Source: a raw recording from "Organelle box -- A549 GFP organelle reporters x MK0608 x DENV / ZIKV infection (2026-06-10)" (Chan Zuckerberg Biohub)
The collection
Live human A549 lung adenocarcinoma cells carrying one GFP organelle marker and one mCherry virus reporter, filmed on a spinning-disk confocal, uninfected or with dengue or Zika virus, with MK-0608 (an inhibitor of viral genome replication) or its solvent DMSO.

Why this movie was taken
It is one field of well 01, uninfected with 30 uM MK-0608; other movies show uninfected cells in DMSO and Zika-infected cells with either treatment. Top left: GFP-G3BP1, a stress granule marker (maximum projection, which may miss part of the cells' depth). Top right: label-free phase, one plane. Bottom left: mCherry pAL17, a ZIKV translocation sensor; from general knowledge, such sensors sit in the endoplasmic reticulum and move to the nucleus when cut by viral protease. Bottom right: merge, GFP green, mCherry magenta. Four frames, 0, 6, 12 and 18 h after the first; 0.352 µm per pixel. Gamma 0.7, fixed contrast; bright parts may saturate. Bleaching, drift and focus are uncorrected, and cells can move, divide or detach unseen between frames.

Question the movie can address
Without virus but with the drug, how are G3BP1 and the reporter distributed, and do they or the cells change over 18 h?

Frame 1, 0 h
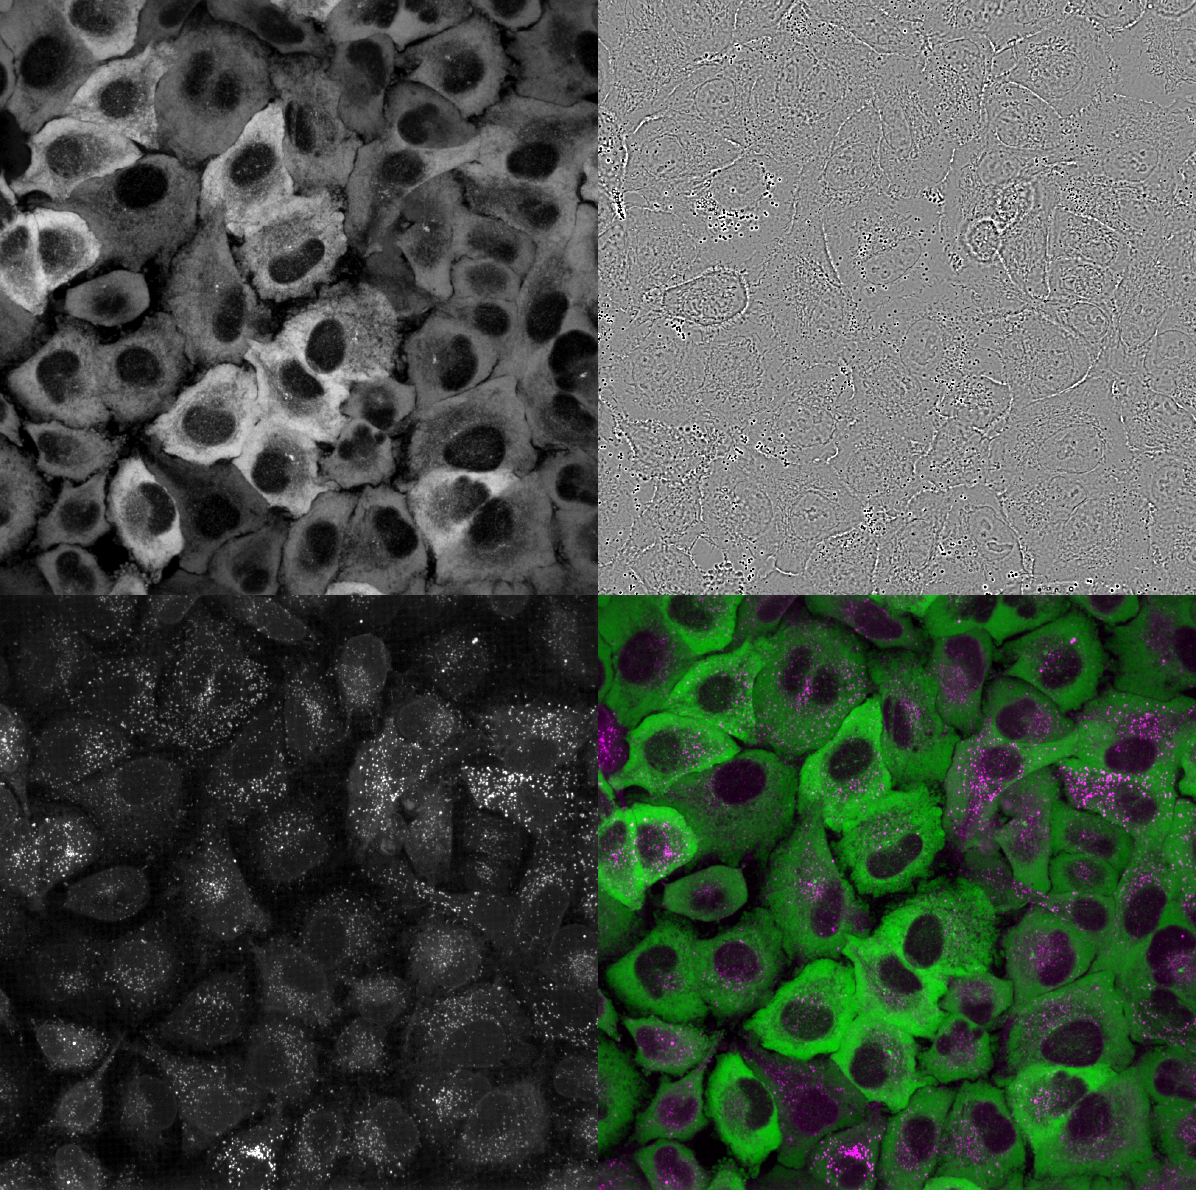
These A549 cells form a nearly confluent epithelial sheet, and the experiment asks whether MK-0608 alone disturbs them. G3BP1 is an RNA-binding protein that normally stays dispersed in the cytosol; when stress halts translation initiation, it condenses with stalled mRNAs into stress granules. MK-0608 is a nucleoside analogue aimed at the viral RNA polymerase, so with no virus present it has no intended target, and any response here would point to an off-target effect or to the culture itself.

At the first time point the cells look largely unstressed. G3BP1 fills the cytoplasm and is mostly excluded from nuclei, with only a few small specks in some cells rather than the many granules of a stress response. Its level differs greatly between neighbours, most likely reflecting unequal expression of the tagged protein. Most cells are flat and spread, though a few are compact or rounded in phase. Nuclear shape already varies: one small cell has a nucleus of several lobes and a large cell has two G3BP1-free voids, so irregular nuclei are part of the culture from the start of filming, whatever their cause.

The pAL17 sensor shows a weak haze plus puncta, often clustered beside the nucleus. The haze faintly outlines some nuclei, as an ER-anchored protein in the nuclear envelope would, and is on average no stronger over nuclei than around them, as expected without viral protease. The puncta are probably lysosomes holding degradation-resistant mCherry, or sensor aggregates; no marker here distinguishes these.

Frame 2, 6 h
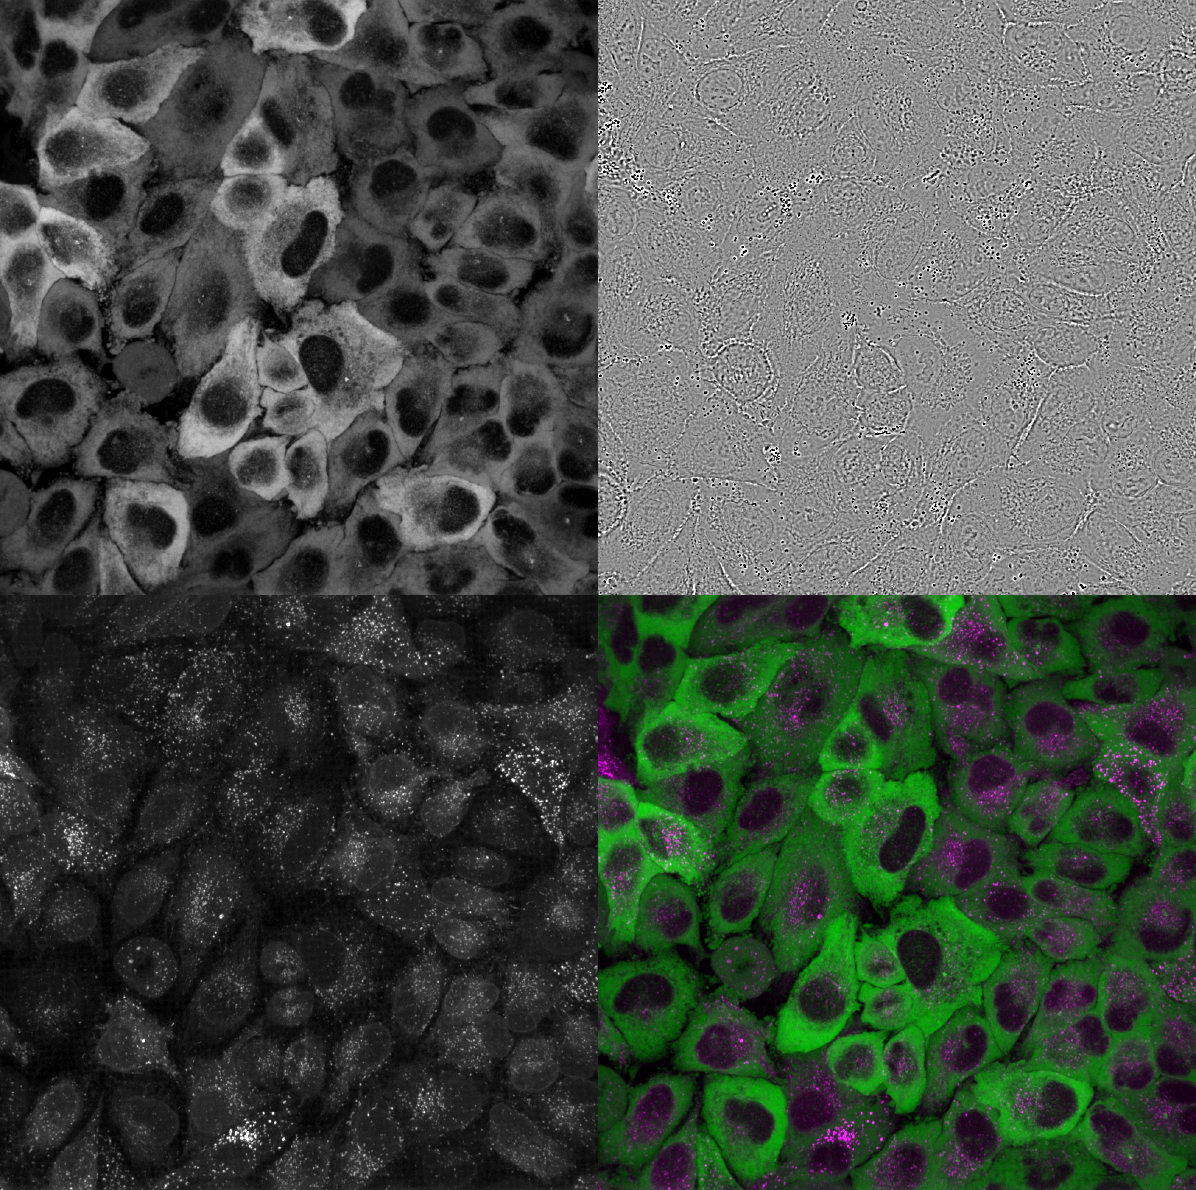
Cell division continues in the presence of the drug. Where three strongly G3BP1-expressing cells stood at 0 h, there are now three pairs of smaller adjoining cells, each pair matched in G3BP1 level. These are probably sisters that split the parental cytoplasm, though cytokinesis itself fell between frames; one pair is still compact and sharply outlined in phase, as if it had divided recently. A flat cell with one oval nucleus has become a sphere beside a gap in the sheet and is very probably in metaphase: G3BP1 spreads through it with no nuclear void, as expected once the nuclear envelope breaks down, a dark band about 6 µm long crosses its centre where aligned chromosomes would exclude the protein, and pAL17 is also kept out of that central zone. A second rounded cell without a nuclear void, cut by the edge of the field, is probably mitotic too. MK-0608 therefore does not appear to block the cell cycle here, but without the DMSO field a slowdown cannot be excluded.

G3BP1 stays diffuse with only scattered specks, arguing against a sustained stress granule response; a brief one could have been missed. The pAL17 sensor remains as haze and puncta without clear nuclear build-up, and the haze looks stronger in compact cells, probably because they are thicker.

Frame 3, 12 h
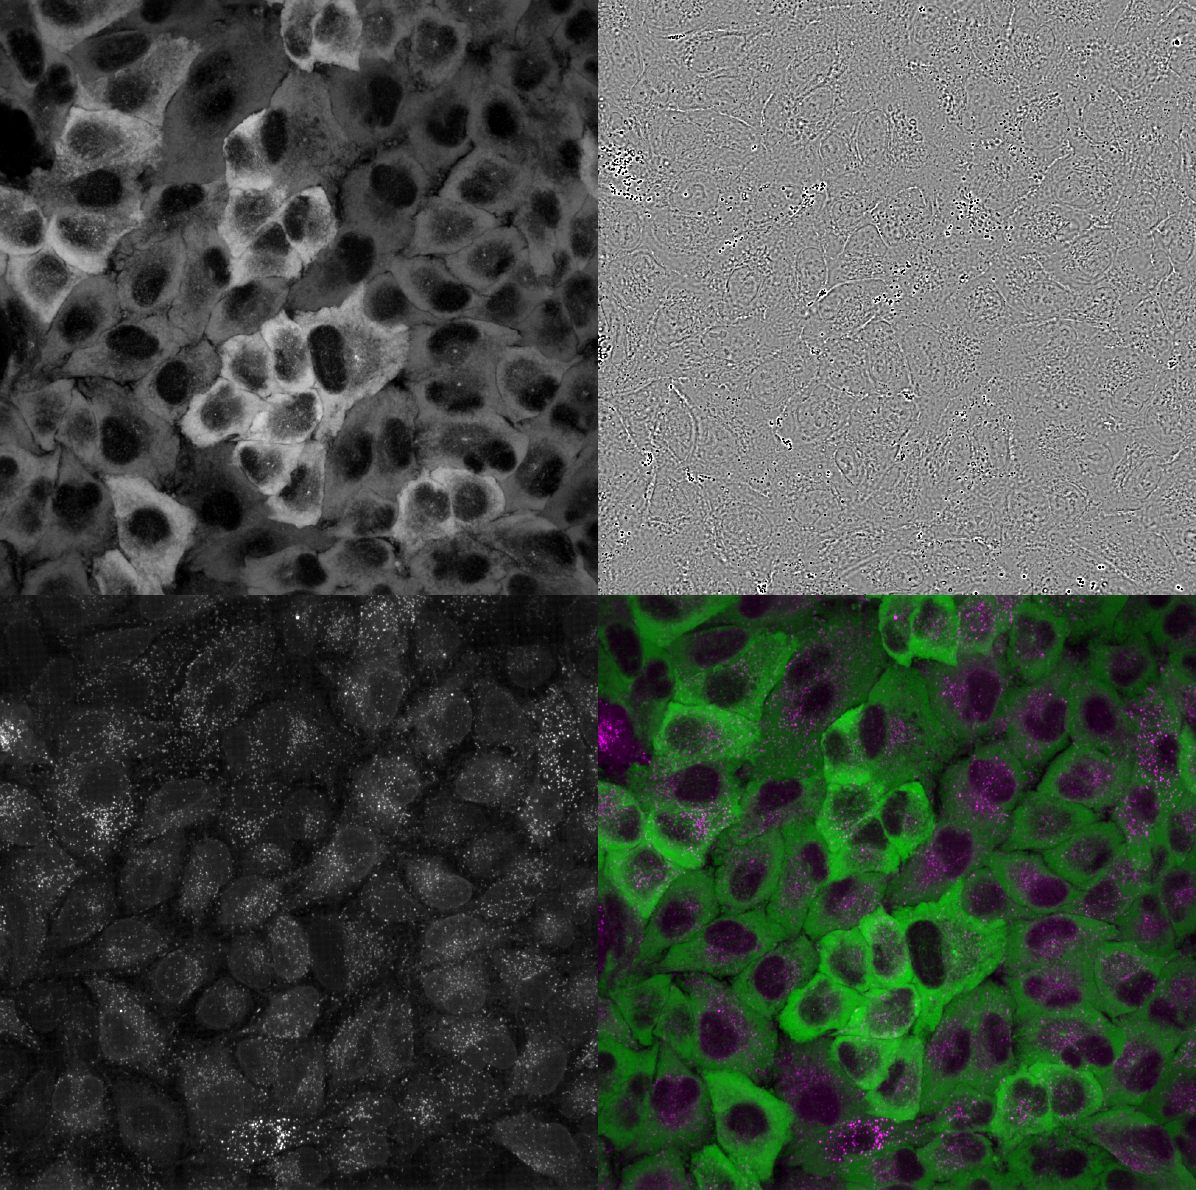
The sheet keeps proliferating under MK-0608, and the cell-free gaps between cells have almost closed. Several strongly G3BP1-expressing cells have probably divided since 6 h: the large cell with an elongated nucleus is replaced by two smaller adjoining cells of matching G3BP1 level, as is a bright cell near the lower edge of the sheet. Another bright cell, beside an earlier sister pair, also appears to have split, making a cluster of four small cells. Their larger neighbour remains undivided. The spherical mitotic cell is gone, and two flat, adjoining cells, each with its own oval nucleus and similar G3BP1 levels, now straddle its place. They are probably its daughters, which would mean that a mitosis caught under the drug went on to completion; descent was not followed directly. Twelve hours of imaging thus give no sign of a lasting cell-cycle block, though its rate still needs the DMSO comparison.

G3BP1 remains diffuse and cytoplasmic, with sparse specks, so neither drug nor crowding has triggered a visible stress granule response. The pAL17 sensor keeps its haze and puncta; some haze overlies nuclei but does not concentrate there, giving no sign of reporter cleavage.

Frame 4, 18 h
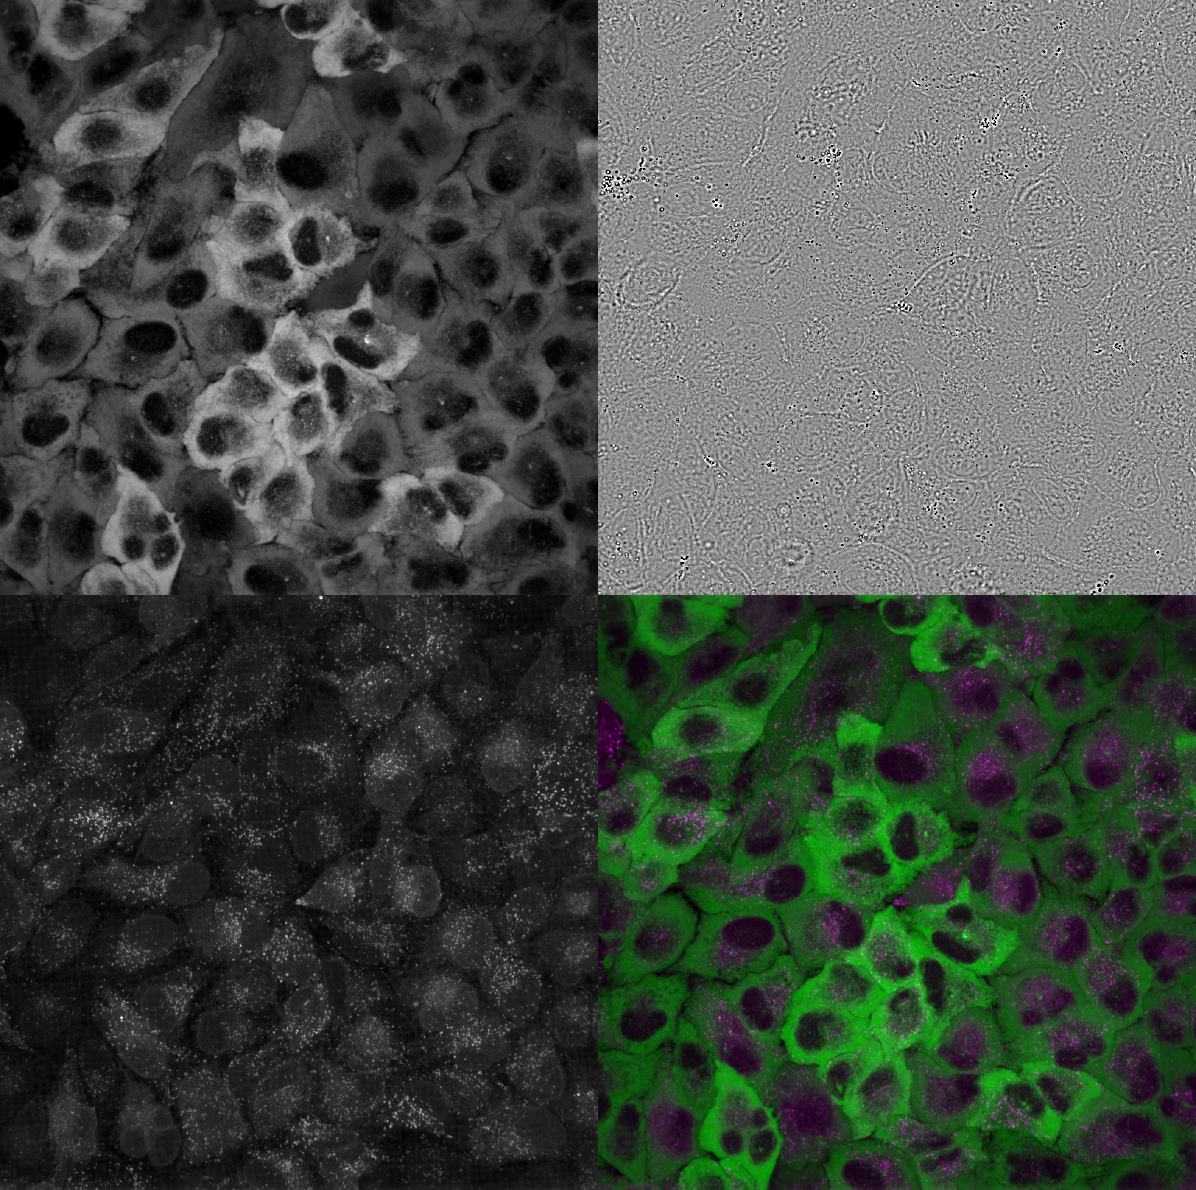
Cells still divide between 12 and 18 h of imaging in MK-0608, but some nuclei now look abnormal. The large, strongly G3BP1-expressing cell that was undivided at 12 h is now probably two cells, each with an elongated nucleus about 20 µm long. One of them also has a second nuclear void some 7 to 9 µm across, which is large for a micronucleus around one lost chromosome and more likely a nuclear lobe or second nucleus. Elsewhere, a bright cell that had one round nucleus now holds three G3BP1-free voids within one cytoplasm, about 5 to 12 µm across. The pAL17 haze draws a rim round each, so they are probably enveloped nuclear bodies or lobes rather than vacuoles. A faulty mitosis, failed cytokinesis or lobing of one nucleus could produce this. Lobed nuclei were already present in this sheet at 0 h, and vehicle-treated sheets of the same cells also contain cells with lobed nuclei or three voids, so these shapes do not point to MK-0608.

G3BP1 otherwise stays diffuse. The bright specks in the cell with two voids resemble a focus already present in its undivided precursor, so they are not a new sheet-wide stress granule response. The pAL17 sensor remains as haze and puncta with no clear nuclear shift, though the brightest puncta are now much fewer than at 0 h. The sheet stays attached, without widespread rounding.

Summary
These A549 cells form an epithelial sheet that kept dividing in MK-0608 without virus. G3BP1 normally stays dispersed in the cytosol and condenses with stalled mRNAs when translation initiation fails; the pAL17 sensor is expected to move to the nucleus only when viral protease cuts it. At 0 h, G3BP1 was diffuse and largely outside nuclei, at very different levels between neighbours, while pAL17 formed a haze and puncta; a few nuclei were already lobed. By 6 h, three strongly G3BP1-expressing cells had been replaced by matched pairs, and a rounded cell with a dark central band was very probably in metaphase. By 12 h, more bright cells had probably divided, two flat cells, probably daughters, lay where the rounded cell had been, and the gaps in the sheet had nearly closed. By 18 h, the large cell undivided at 12 h had probably divided as well, and one bright cell contained three G3BP1-free voids. Throughout, G3BP1 stayed diffuse with sparse specks, pAL17 showed no clear nuclear build-up, and the sheet stayed attached.

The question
The movie largely answers it. All four frames show diffuse, mainly cytoplasmic G3BP1 with few specks, and pAL17 as haze and puncta at about the same average level over nuclei as around them (ratio 1.0 to 1.2). So the field shows neither a sustained stress granule response nor sensor cleavage. Both reporters can respond: in a Zika-infected, DMSO-treated field of the same experiment, many cells gained bright G3BP1 granules between 6 and 12 h and pAL17 filled many nuclei, its typical nuclear ratio rising from about 1.1 to 2. The cells here do change, through division and crowding. Two uninfected DMSO fields look alike: diffuse G3BP1, dividing cells, closing gaps, and lobed or multi-void nuclei present from 0 h. These nuclei therefore give no evidence of a drug effect. Whether MK-0608 slows division remains open, since neither division rates nor nuclear errors were counted over several wells. Six-hour gaps could hide brief stress granules, and a maximum projection can miss depth and overlay cytoplasmic haze on nuclei.

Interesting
Strongly G3BP1-expressing cells give rise to pairs of similar brightness, and by 12 to 18 h they form a bright patch. Daughters probably inherit both the protein and a stable expression level. I am fairly confident about the matching, less about lineage; imaging every 10 minutes would establish descent. G3BP1 overexpression alone can drive stress granule assembly in other work (PMC13036192), yet even the brightest cells here stay diffuse, so their level is probably below that threshold. An arsenite dose series could test whether bright cells form granules more readily.

The three voids in one cytoplasm at 18 h could reflect faulty mitosis, failed cytokinesis or nuclear lobing. I am confident that the voids are there, and fairly confident that they are nuclear because pAL17 rims each one, but not about their cause. Similar three-void cells in DMSO suggest a trait of this cell line. DNA and lamin staining, with error counts in drug and DMSO, would help.

The brightest pAL17 puncta dwindle, from about 260 to 35 above a fixed high threshold. They also fall in the two DMSO fields, by about half, so the drug is not needed for the loss. Division may dilute long-lived lysosomal or aggregated sensor; bleaching is another possibility, and a less sharp phase image at 18 h suggests that focus may add to the steeper loss here. I am confident of the loss, not its cause. LAMP1 co-labelling, per-cell tracking and lower light exposure would separate these explanations.

